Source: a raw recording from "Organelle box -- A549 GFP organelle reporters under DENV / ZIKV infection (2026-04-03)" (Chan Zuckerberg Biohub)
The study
Live A549 human lung adenocarcinoma cells, each well carrying one GFP-tagged organelle marker, were imaged in 3D every 6 hours on a spinning-disk confocal, in two uninfected wells, one Dengue-virus well and one Zika-virus well.

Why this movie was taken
It is one field of an uninfected control well (B6), for comparison with infected wells carrying the same marker (17 control fields in wells A6 and B6, 9 Dengue in C6, 9 Zika in D6). It was not chosen for what it shows and may be uneventful. Two grey panels show the same field. Left: GFP-MAP1LC3B, a marker for autophagosomes, as a maximum projection that may not span the cells' whole depth; gamma 0.7, reduced in size, brightest parts can saturate. Right: label-free phase, one plane, reconstructed from brightfield. No channel reports infection; the machine-predicted nucleus and membrane channels are not shown. 0.352 µm per pixel. Only 4 frames, at 0, 6, 12 and 18 h after the first frame, so cells can move, divide or detach unseen between frames. Contrast is fixed; bleaching, drift and focus are uncorrected. Fields of one well may overlap.

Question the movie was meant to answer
Without virus, how do the MAP1LC3B signal and the cells' number, shape and arrangement compare across 18 h, if they change at all?

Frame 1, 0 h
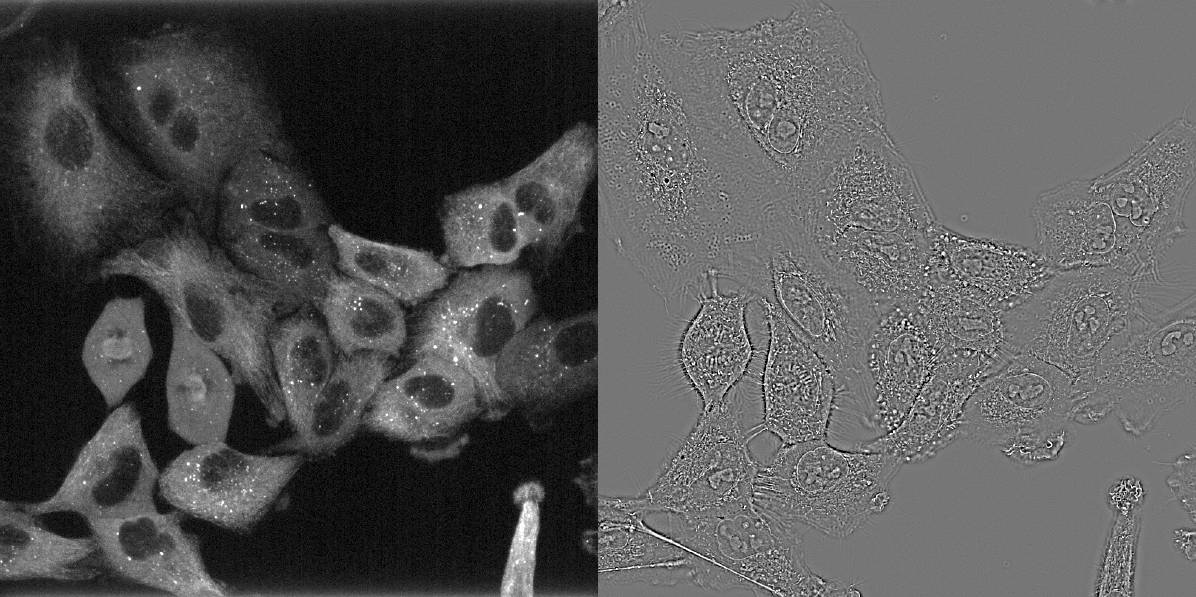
These A549 lung carcinoma cells carry GFP-MAP1LC3B, which reports two pools of one protein. Unlipidated LC3 is diffuse in the cytosol; once conjugated to phosphatidylethanolamine it sits on autophagosome membranes and appears as puncta. Autophagosomes fuse with lysosomes, so puncta number reflects formation minus clearance, not flux. Flaviviruses are known to remodel autophagy; this uninfected field asks what 18 h of ordinary culture does by itself.

The cells now form a loose, subconfluent patch with free space to spread or divide into. Most are flat and adherent, with intact nuclei, some of them lobed, that exclude much of the reporter. Puncta differ strongly between neighbours: several cells in the central cluster hold many beside the nucleus, whereas the two large, thinly spread cells at the patch's upper edge are dim with few, one of them apparently binucleate. This is consistent with uneven basal autophagy, though expression and cell thickness also vary. Faint fibrous LC3 texture in some cells may be microtubule-associated.

Two neighbouring compact cells lack a dark nucleus and are probably in mitosis, with retraction fibres at their edges. In each, LC3 fills a bright central zone between two dark bands about 10 µm apart, where phase shows rod-like bodies. This suggests anaphase, with separated chromosomes excluding LC3 and the reporter enriched on the spindle between them, though without a DNA marker metaphase is not ruled out. Their puncta are small and scattered; autophagosome numbers are known to fall in mitosis, but LC3 puncta are a poor readout of synthesis in so brief a phase (PMC7138195).

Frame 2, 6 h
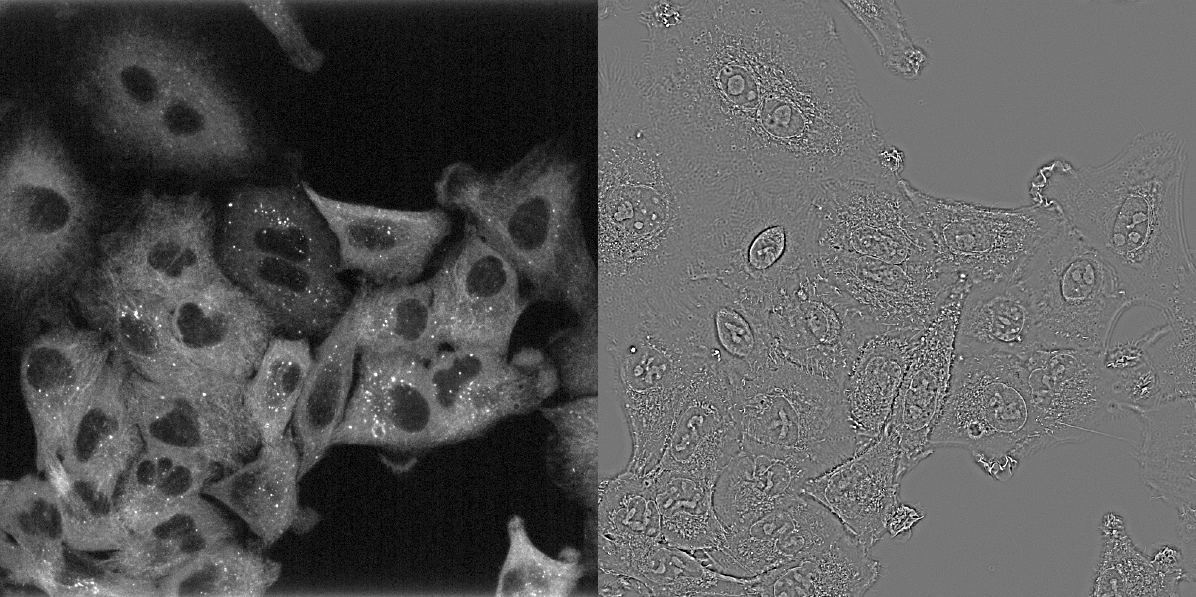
The patch has grown more crowded on the side where the two probable mitotic cells were. Neither remains there in mitotic form, and flat interphase cells in broad contact now fill the open space around them. Probably both completed division and their daughters respread, for which six hours is ample. Two divisions would add only two of about five extra nuclei here, however, so arriving cells or other divisions probably contribute, and no daughter can be traced. Several nuclei are notched or lobed, and one cell has three nuclear lobes or separate nuclei, which hints at faulty chromosome segregation. Lobing need not mean recent mitotic exit, because some interphase cells already had lobed nuclei at 0 h.

Many of these cells carry diffuse, finely fibrous LC3 with few prominent puncta. An interphase neighbour of the mitotic cells looked the same at 0 h, and autophagosome synthesis is known to resume once division is complete (PMC7138195), so this may be an ordinary interphase state rather than incomplete recovery from mitosis. In contrast, the dim pair of nuclei beside them, still identifiable, keeps abundant puncta, so a cell's puncta level can persist for hours without infection. The large binucleate cell also remains dim and puncta-poor, with its two nuclei intact. One cell with a round nucleus holds an LC3 ring about 5 µm across, much larger than a usual autophagosome; LC3 on an endolysosomal vacuole (known elsewhere, PMC5813257) is one possibility.

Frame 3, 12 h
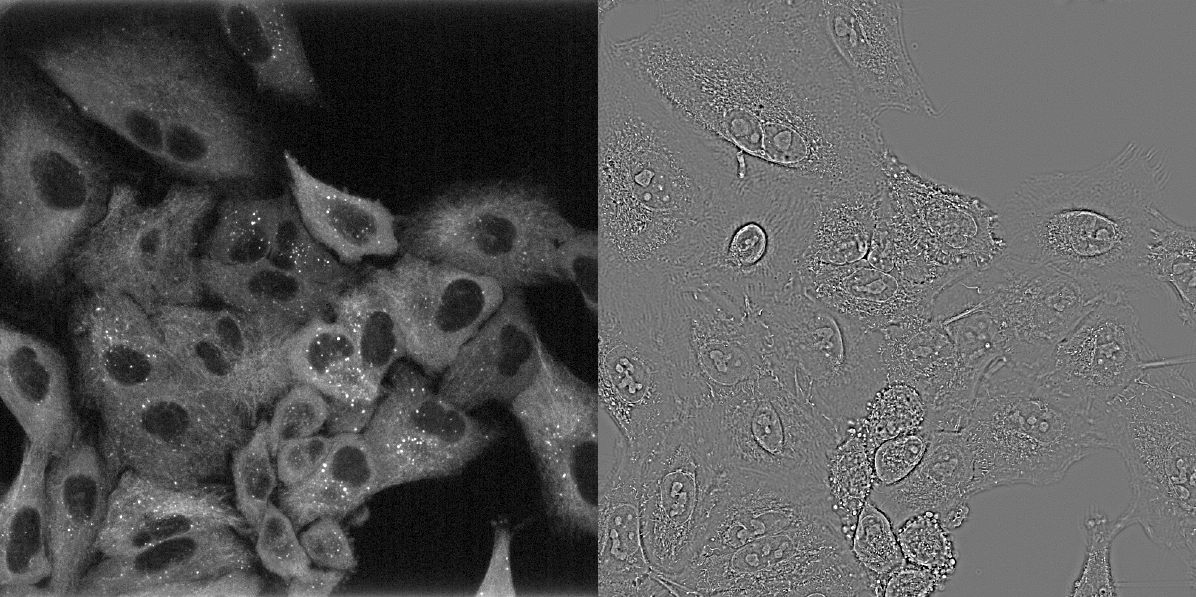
The patch has probably gained cells through both division and migration. Where three elongated or triangular cells lay at the lower free margin, about six small, closely packed cells now sit. Their doubled number, small nuclei and compact bodies suit recently born daughters that have not yet respread. Their LC3 is mostly diffuse with small puncta, few per cell because the cells are small rather than because puncta are sparse. The division itself fell between frames, and refractile blebs along several margins, also present on compact interphase cells at 0 h, could equally mark contraction, crowding or stress. Other cells have moved in: the process at the upper edge now has its nucleated body in view, and a large puncta-bearing cell, whose edge already showed at 6 h, has spread further in opposite the small group.

Autophagosome levels remain individual. The neighbouring cells with round and lobed nuclei, still recognisable, both keep puncta beside their nuclei, although the large LC3 ring near the round nucleus is gone, as expected if individual compartments turn over while the pool persists. The dim paired-nuclei cells also stay puncta-rich, but a third nucleus now lies against them, from a division or a neighbour pushing in. The large binucleate cell stays dim and puncta-poor, but its nuclei now lie near its inner margin, probably because the cell has repolarised. The patch shows no general rise in puncta.

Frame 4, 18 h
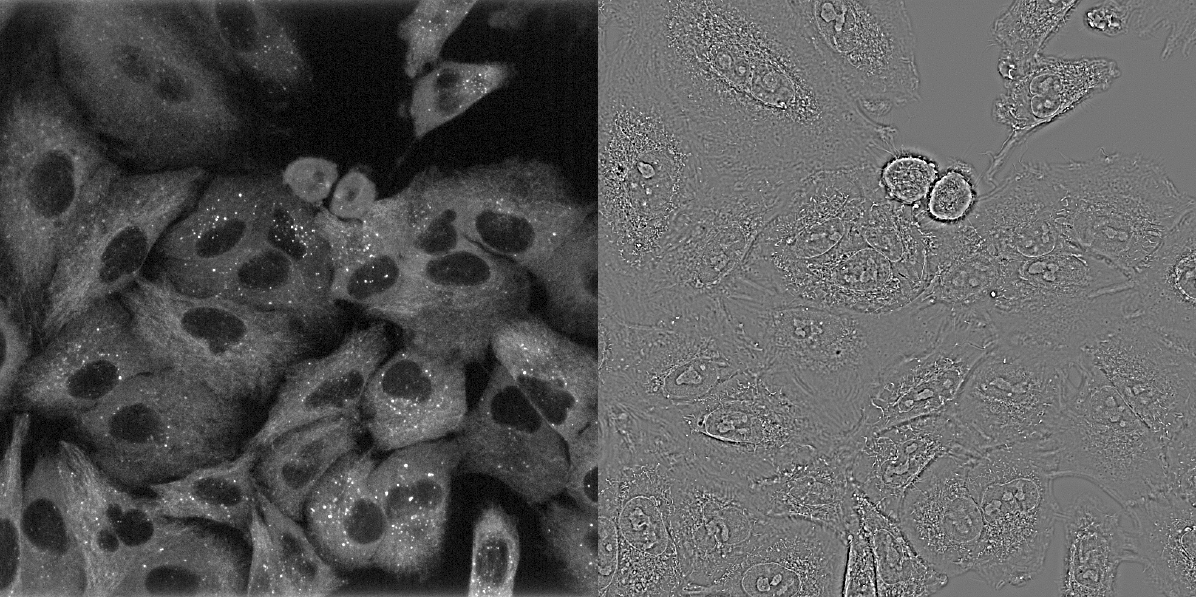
The patch continues to fill in, and the cells that were compact are respreading. Where the small, tightly packed cells sat at the lower margin, flat and elongated interphase cells with fibrous LC3 now lie. This fits the idea that those cells were recent daughters, but a temporary contraction would reverse in the same way, and six hours apart none can be matched individually.

At the upper margin, two rounded cells of similar size now touch near where a compact, pointed cell stood at 12 h. They are probably its daughters soon after division: phase shows rounded, refractile bodies about 15 to 18 µm across, and their LC3 is mostly diffuse with few puncta, as in the mitotic cells at 0 h. Migrating cells have entered the free space beyond, one trailing a long process. One lower cell has a nucleus in several pieces, again suggesting faulty segregation.

The neighbours with round and lobed nuclei still keep abundant puncta, as do the dim cells now grouped around three nuclei, while the binucleate cell stays dim. Thus, across 18 h, uninfected cells become more crowded and change shape, while puncta per unit of cell area stay level, at about 2.5 to 2.8 per 100 µm² in every frame.

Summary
These uninfected A549 cells grow, divide and crawl while running basal autophagy, in which LC3 moves between a diffuse cytosolic pool and puncta on autophagosome membranes. At 0 h they form a loose patch, and two compact cells without a dark nucleus, with LC3 enriched between two dark bands about 10 µm apart, are in mitosis, probably anaphase. By 6 h flat interphase cells fill that region, consistent with division and respreading plus arriving cells. At 12 h a tight group of about six small, partly blebbed cells lies at the lower margin where three lay before. By 18 h flat or elongated cells occupy that place, while two touching round cells, probably new daughters, sit at the upper margin. No division was caught from start to finish, and migration clearly adds cells too.

Puncta remain uneven throughout. The dim cells with paired nuclei stay puncta-rich (about 3 to 4 per 100 µm²), although a third nucleus lies beside them from 12 h, whereas the large binucleate cell stays puncta-poor (about 1.4 falling to 0.5). Rounded cells hold mostly diffuse LC3.

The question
Partly answered. Without virus, the cells become more numerous in view (about 21, 27, 32 and 36 nuclei or mitotic cells, counted by eye) and fill much of the open space: the area with clear LC3 signal rises from 47 to 68% of the field, an underestimate where cells are thin. They change from a loose patch to broad contact, with one local group compact at 12 h, mitotic cells at 0 h and a rounded pair at 18 h. LC3 puncta show no patch-wide rise or fall, at 2.5 to 2.8 per 100 µm² in each frame, and differences between followed cells exceed any change over time. Mean LC3 brightness within the cell area drops about 13%, which thinner spreading, focus or bleaching could cause. Division and migration cannot be separated as sources of new cells, and puncta number does not measure flux. Three other uninfected fields also filled in, with puncta densities from 1.6 to 3.7, one ending higher than it began. One field therefore cannot define the control range, and it says nothing about virus effects.

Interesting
1. *Abnormal nuclei.* Lobed or multipart nuclei are present in every frame, most strikingly at 6 and 18 h, as well as in other uninfected fields, and one binucleate cell persists without visible division. This could mean faulty segregation or failed cytokinesis. The shapes are clear; the cause is uncertain. Image H2B and a membrane marker every few minutes, then stain lamin and centromeres.

2. *Stable individual puncta levels.* The dim paired-nuclei cells keep bright puncta against a weak diffuse pool. They may have more lipidated LC3, slower clearance or simply lower reporter expression. I am moderately confident of persistence, less so of identity after 12 h. Track cells with tandem mCherry-GFP-LC3, with and without bafilomycin, and stain endogenous LC3.

3. *Non-punctate LC3.* LC3 concentrates between the dark bands of the mitotic cells at 0 h, where a spindle midzone would lie, and looks fibrous in many spread cells. LC3 is a known microtubule-binding protein (PMC2843706), so it may associate with microtubules independently of lipidation; this is tentative, since organelle exclusion or overexpression could contribute. Co-image tubulin and DNA, add nocodazole and compare lipidation-defective G120A LC3.

